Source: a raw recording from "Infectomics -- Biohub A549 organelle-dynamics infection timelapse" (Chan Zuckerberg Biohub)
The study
Live human lung adenocarcinoma cells (A549) carrying fluorescent organelle reporters are filmed over time on Mantis, a combined label-free and light-sheet microscope, to follow cell organisation with and without Zika or dengue virus. This experiment has four fields of uninfected cells (well B1) and four of cells given dengue virus at MOI 5 (well B2).

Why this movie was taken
It is one uninfected control field, with no virus or vehicle added. Top panel: fluorescence, green = H2B (nucleus), magenta = CAAX (plasma membrane). Bottom panel: label-free phase of the same field, one plane. No channel reports infection. 125 frames, 10 min apart, from 3 h to 23.67 h after the other wells were infected (taking the archive's 'hours post perturbation' as the first frame); 0.191 µm per pixel. Fluorescence is a projection that may not span the whole cell depth, shown at fixed contrast with gamma 0.7; the brightest parts can saturate. Bleaching, drift and focus are not corrected, so brightness or sharpness changes need not be biological. Fields of one well may overlap and are not independent replicates. The field was not chosen for any event.

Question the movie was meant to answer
How do the nuclei, membranes, shape, position and number of uninfected A549 cells behave over about 21 h, as a baseline for the dengue-infected wells?

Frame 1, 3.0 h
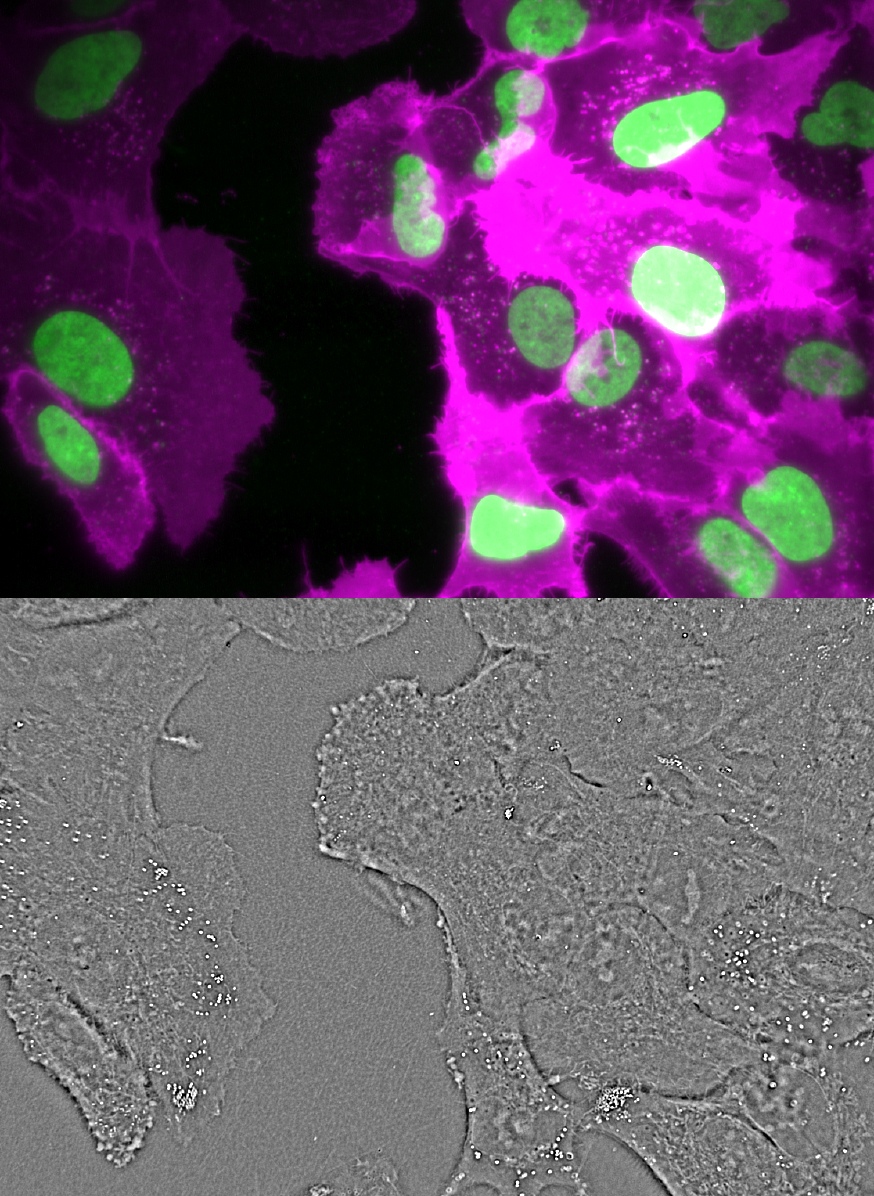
These are A549 cells, a lung adenocarcinoma line that grows as a spreading, motile epithelial sheet. H2B is built into nucleosomes, so it reports chromatin and would reveal mitotic condensation or apoptotic fragmentation. The CAAX tag is lipidated and anchors in the inner leaflet of the plasma membrane, tracing cell edges and, in part, endomembranes. With no virus added, the movie asks how much crawling, division, reshaping and death these cells show by themselves, the baseline against which dengue effects must be judged.

At 3 h the cells are attached and well spread, and all of the roughly sixteen nuclei in view appear to be in interphase, with decondensed chromatin. Two groups face each other across bare substrate, and their free margins form broad lamellae fringed with fine spikes, which suggests active protrusion, though one frame cannot show direction. On the crowded side, neighbours overlap, so CAAX membrane crosses some nuclei. CAAX puncta near the nuclei are probably endosomes or Golgi-derived vesicles, and the refractile phase granules may be lipid droplets or lysosome-related bodies. Reporter level varies greatly between cells, probably reflecting expression. One nucleus is indented and another is lobed or fragmented; such irregularity is common in cancer lines and does not by itself mean dying cells.

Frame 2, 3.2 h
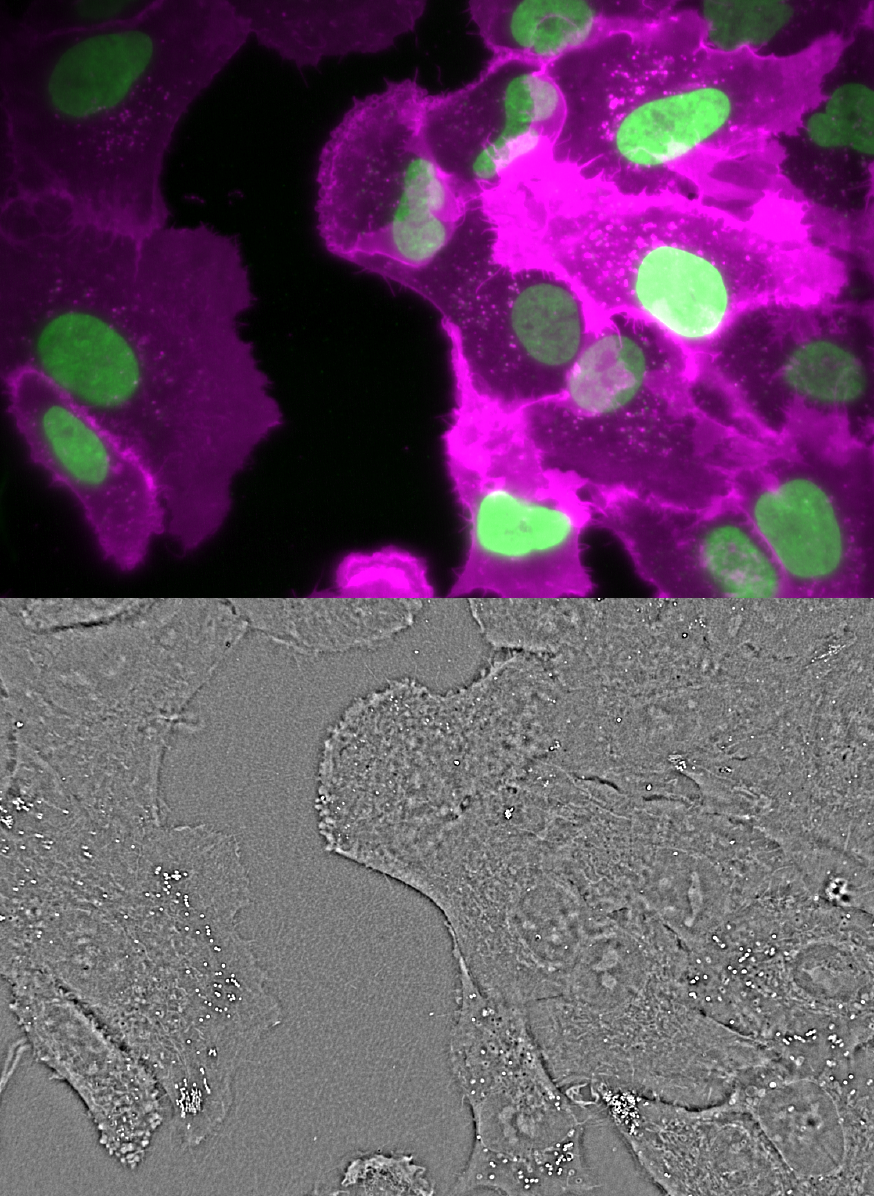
Over these ten minutes the membranes remodel much faster than the cells travel. The cell entering at the bottom of the gap has replaced its flat, spiky margin with a rounded, CAAX-bright band that looks rough in phase. This is probably a ruffle, with actin-driven membrane folding upward instead of gripping the substrate, though partial retraction could look similar. In the crowded group, CAAX membrane now covers most of a nucleus it previously crossed only partly, so a neighbour's thin lamella has probably slid over or under it; the projection cannot say which.

The two broad lamellae facing the gap gain little ground, since most of their small displacement is shared by the whole field and is probably drift. The indented nucleus now has a more pinched waist, suggesting that its envelope is deforming, perhaps under cytoskeletal load, or that it has turned. The lobed nucleus persists without H2B condensation or further break-up, arguing against apoptosis so far. No cell has entered mitosis.

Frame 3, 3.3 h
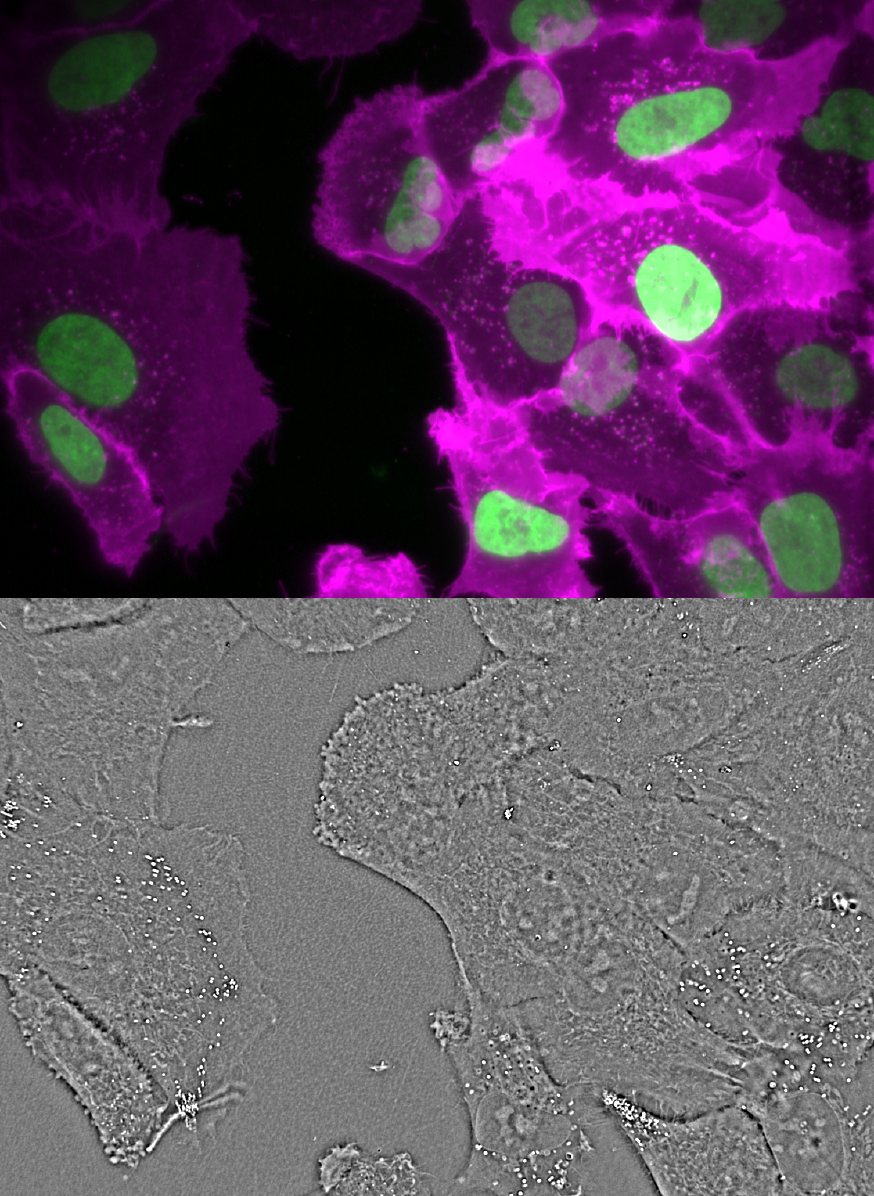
The cell bordering the gap is now sending out a local protrusion: its previously fairly smooth side has produced a CAAX-bright, crumpled knob that is also rough in phase. This is probably an actin-driven ruffle, although a cluster of blebs could look similar. Its partner at the bottom of the gap has broken its rounded band into uneven lobes, so its margin keeps remodelling without clearly advancing. The broad, spiky lamella above moves little, which suggests that protrusion here is local and short-lived rather than a coordinated closing of the gap.

CAAX signal now overlies more of several separate nuclei at once. H2B is bleaching faster than CAAX, by roughly a quarter in these ten minutes, so fading chromatin probably unmasks membrane that was already there; a small depth change may add to it. The earlier inference that one lamella slid across a nucleus is therefore less secure. The indented nucleus now shows several rounded lobes, but turning or changed depth could reveal these without new deformation. The dark cleft in the brightest nucleus matches a rod-like body in phase and is probably a nucleolus, which fits interphase. No cell is dividing or fragmenting.

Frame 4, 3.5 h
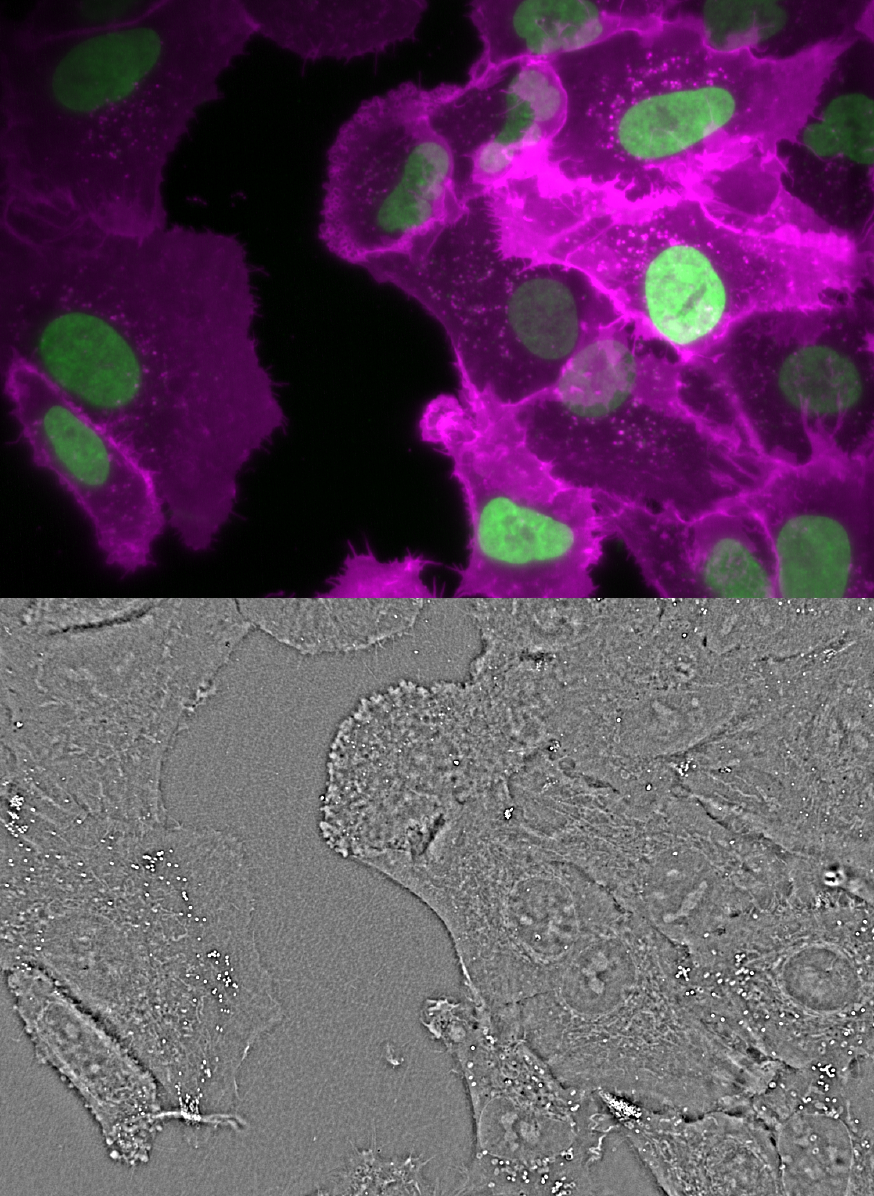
The bottom cell of the gap has stopped ruffling at its free edge: the rounded lobes are gone, leaving a lower, slightly withdrawn margin with thin CAAX spikes. The spikes are probably retraction fibres still stuck to the substrate, though new filopodia could look similar. The neighbouring cell's knob has instead persisted and reorganised into a curled, hollow-centred fold reaching slightly further into the gap. This suits an actin-driven ruffle better than a cluster of blebs, but ruffle closure or macropinocytosis cannot be resolved.

The broad, spiky lamella above has pulled back slightly relative to its neighbours, and its CAAX rim is brighter, probably because the edge is thickening or folding. Its nucleus looks smoother and bilobed, with less overlapping CAAX, so the extra lobes noted at 3.3 h were probably partly membrane overlap or viewing depth rather than lasting deformation. Sharper nuclear outlines in phase also suggest a focus shift. All nuclei remain in interphase.

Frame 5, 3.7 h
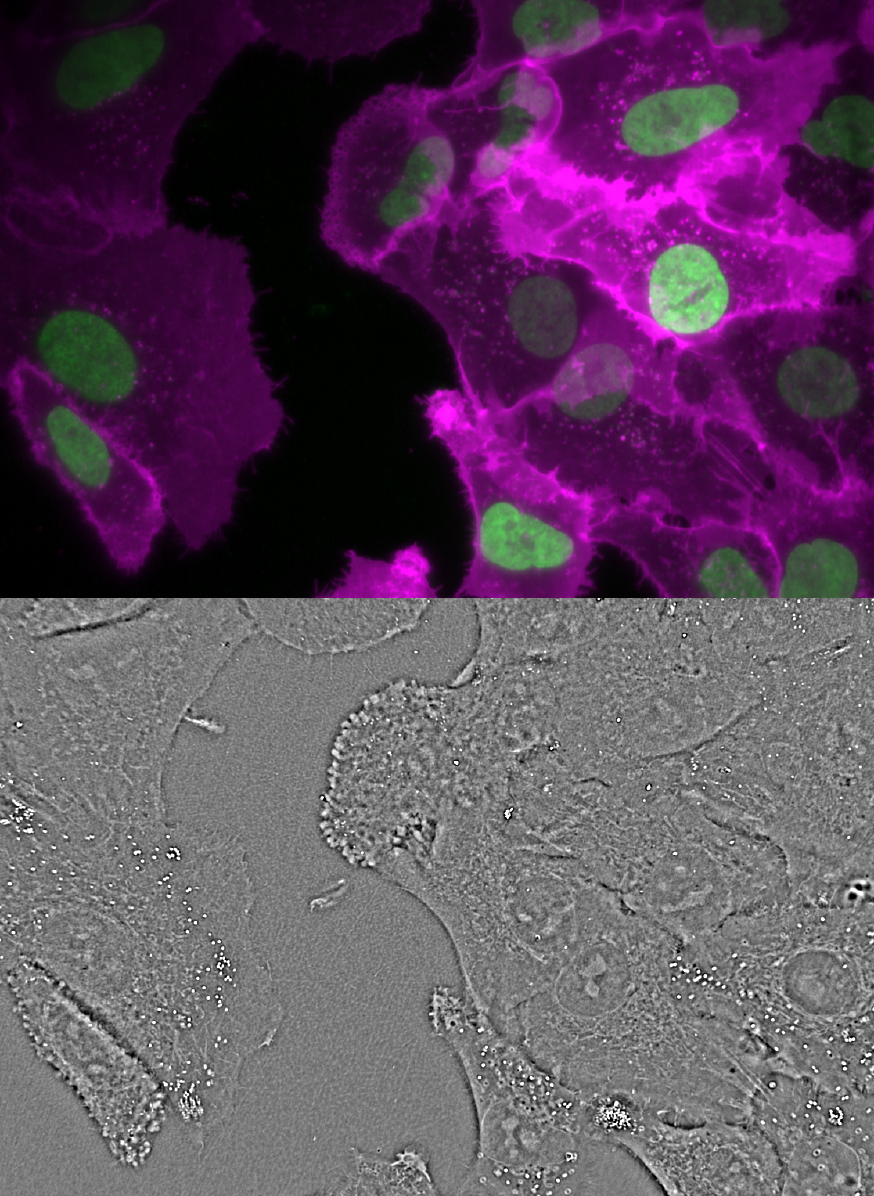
The free margins next to the gap keep cycling through protrusion and folding without net advance. The bottom cell has resumed ruffling after only a brief pause, raising a CAAX-bright, phase-rough knob on one side of its edge. Its neighbour's curled fold has lost its hollow centre and become a compact, spiky crumple, probably because the actin-driven ruffle collapsed onto itself. Closure into a macropinosome remains possible, but no internalised vesicle can be followed.

Within the crowded group, overlapping membranes are also being rearranged. A thin sheet now crosses one dim nucleus with a clear boundary, and a CAAX-poor patch nearby has become a nearly enclosed round window. Neighbouring lamellae are probably spreading around it, though changed depth could contribute. The brightest nucleus has become rounder and its nucleolar cleft longer and differently angled, which suggests slight turning or reshaping. Its chromatin remains decondensed, and no cell shows mitosis or apoptotic fragmentation.

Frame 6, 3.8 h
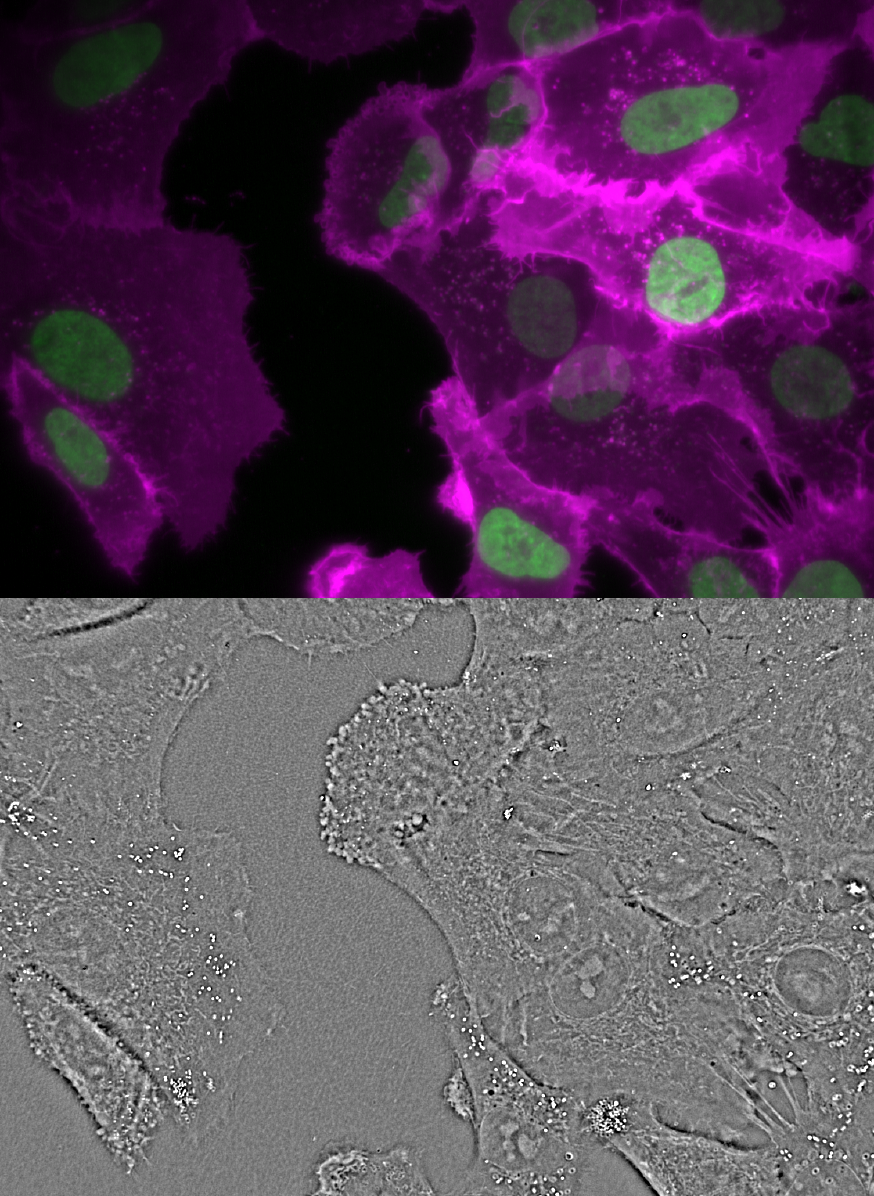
The gap-bordering cell has opened a second site of protrusion: beside its nucleus, a formerly smooth stretch of edge now carries a CAAX-bright, spiky bulge that is rough in phase. Its older knob is meanwhile flattening and dimming, so active ruffling has probably shifted along the edge, perhaps as local Rac-driven actin assembly fades in one place and starts in another. The bottom cell does the same, losing its compact knob while a broad curled fold rises on the other side of its margin. Neither cell advances clearly.

In the crowded group, the round CAAX-poor window has been covered by a thin sheet with a distinct edge, supporting the idea that neighbouring lamellae were spreading across it. Farther into the group, straight processes now fan more clearly from a cell contact, also in phase; they are probably retraction fibres or folds under tension. All nuclei remain in interphase, and the brightest keeps its nucleolar cleft at nearly the same angle.

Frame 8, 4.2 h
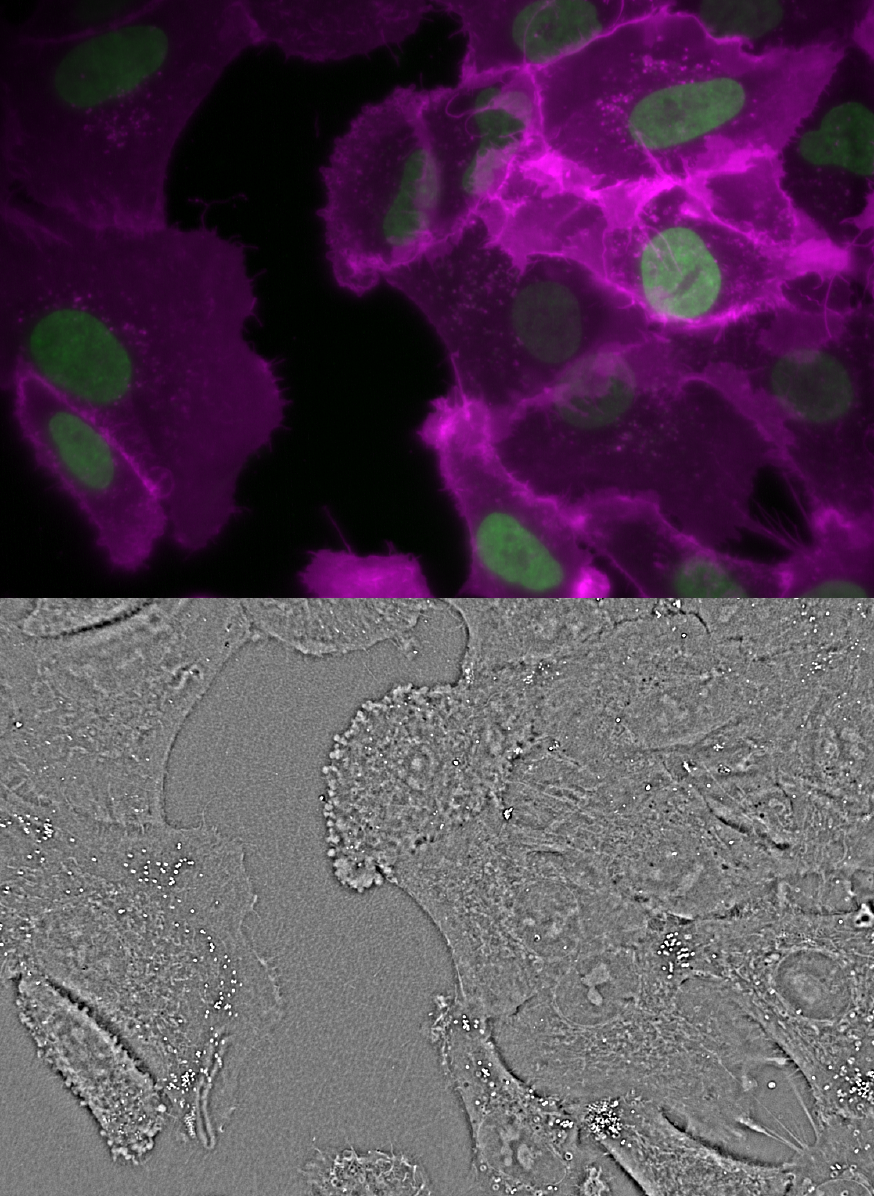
The gap-bordering cell has moved its protrusive activity back to its tip. The bulge beside its nucleus was still present at 4.0 h but has now been resorbed, while the older knob, which I had described as fading, first fanned into spikes and then broadened. A new CAAX-bright, phase-rough knob has also appeared on the cell's opposite side, so ruffling is not confined to the edge facing open substrate. The bottom cell's curled fold has flattened into a broad, spiky margin, with one long thin fibre left extending from it.

Deeper in the crowded group, a cell edge is withdrawing from a neighbour. The CAAX-poor opening there has widened and straight strands now span it, with a smooth, curved edge behind them in phase. This favours retraction fibres over folds, probably held by remaining adhesions as actomyosin pulls the edge in.

H2B is dimmer in several nuclei at once, more likely from focus or bleaching than chromatin change. The lobed nucleus persists without condensation, and no cell is dividing.

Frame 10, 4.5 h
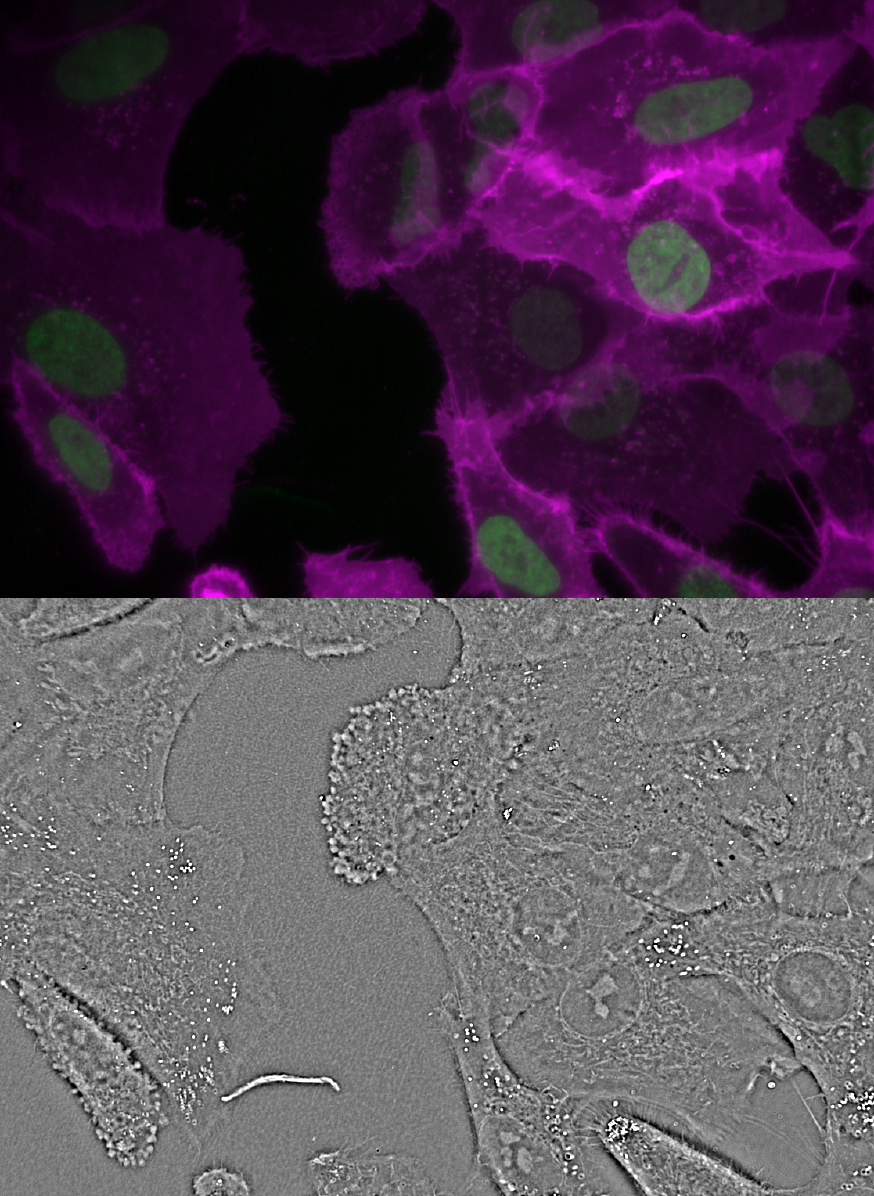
Deep in the crowded group, the gap-bordering cell and its spindle-shaped neighbour are losing contact. Bare substrate opens between them, and the neighbour's edge draws into a smooth CAAX-bright rim with fine spikes, probably retraction fibres. In phase this cell now has a sharper, darker border, which suggests that it is thickening as actomyosin contracts, though a focus shift may add contrast. The knob on the facing side of the gap-bordering cell shrank by 4.3 h and is gone by 4.5 h; its tip knob has also thinned into a spiky margin.

The nearby opening is still spanned by straight CAAX strands, supporting retraction fibres held by adhesions. Around the brightest nucleus, the fold that crossed it has cleared, and the process at the far end of its cell has narrowed to a strand, probably another local retraction.

A small, rounded, CAAX-bright structure has entered at the bottom of the gap; whether it is a cell or a protrusion cannot be told. All visible nuclei remain in interphase.

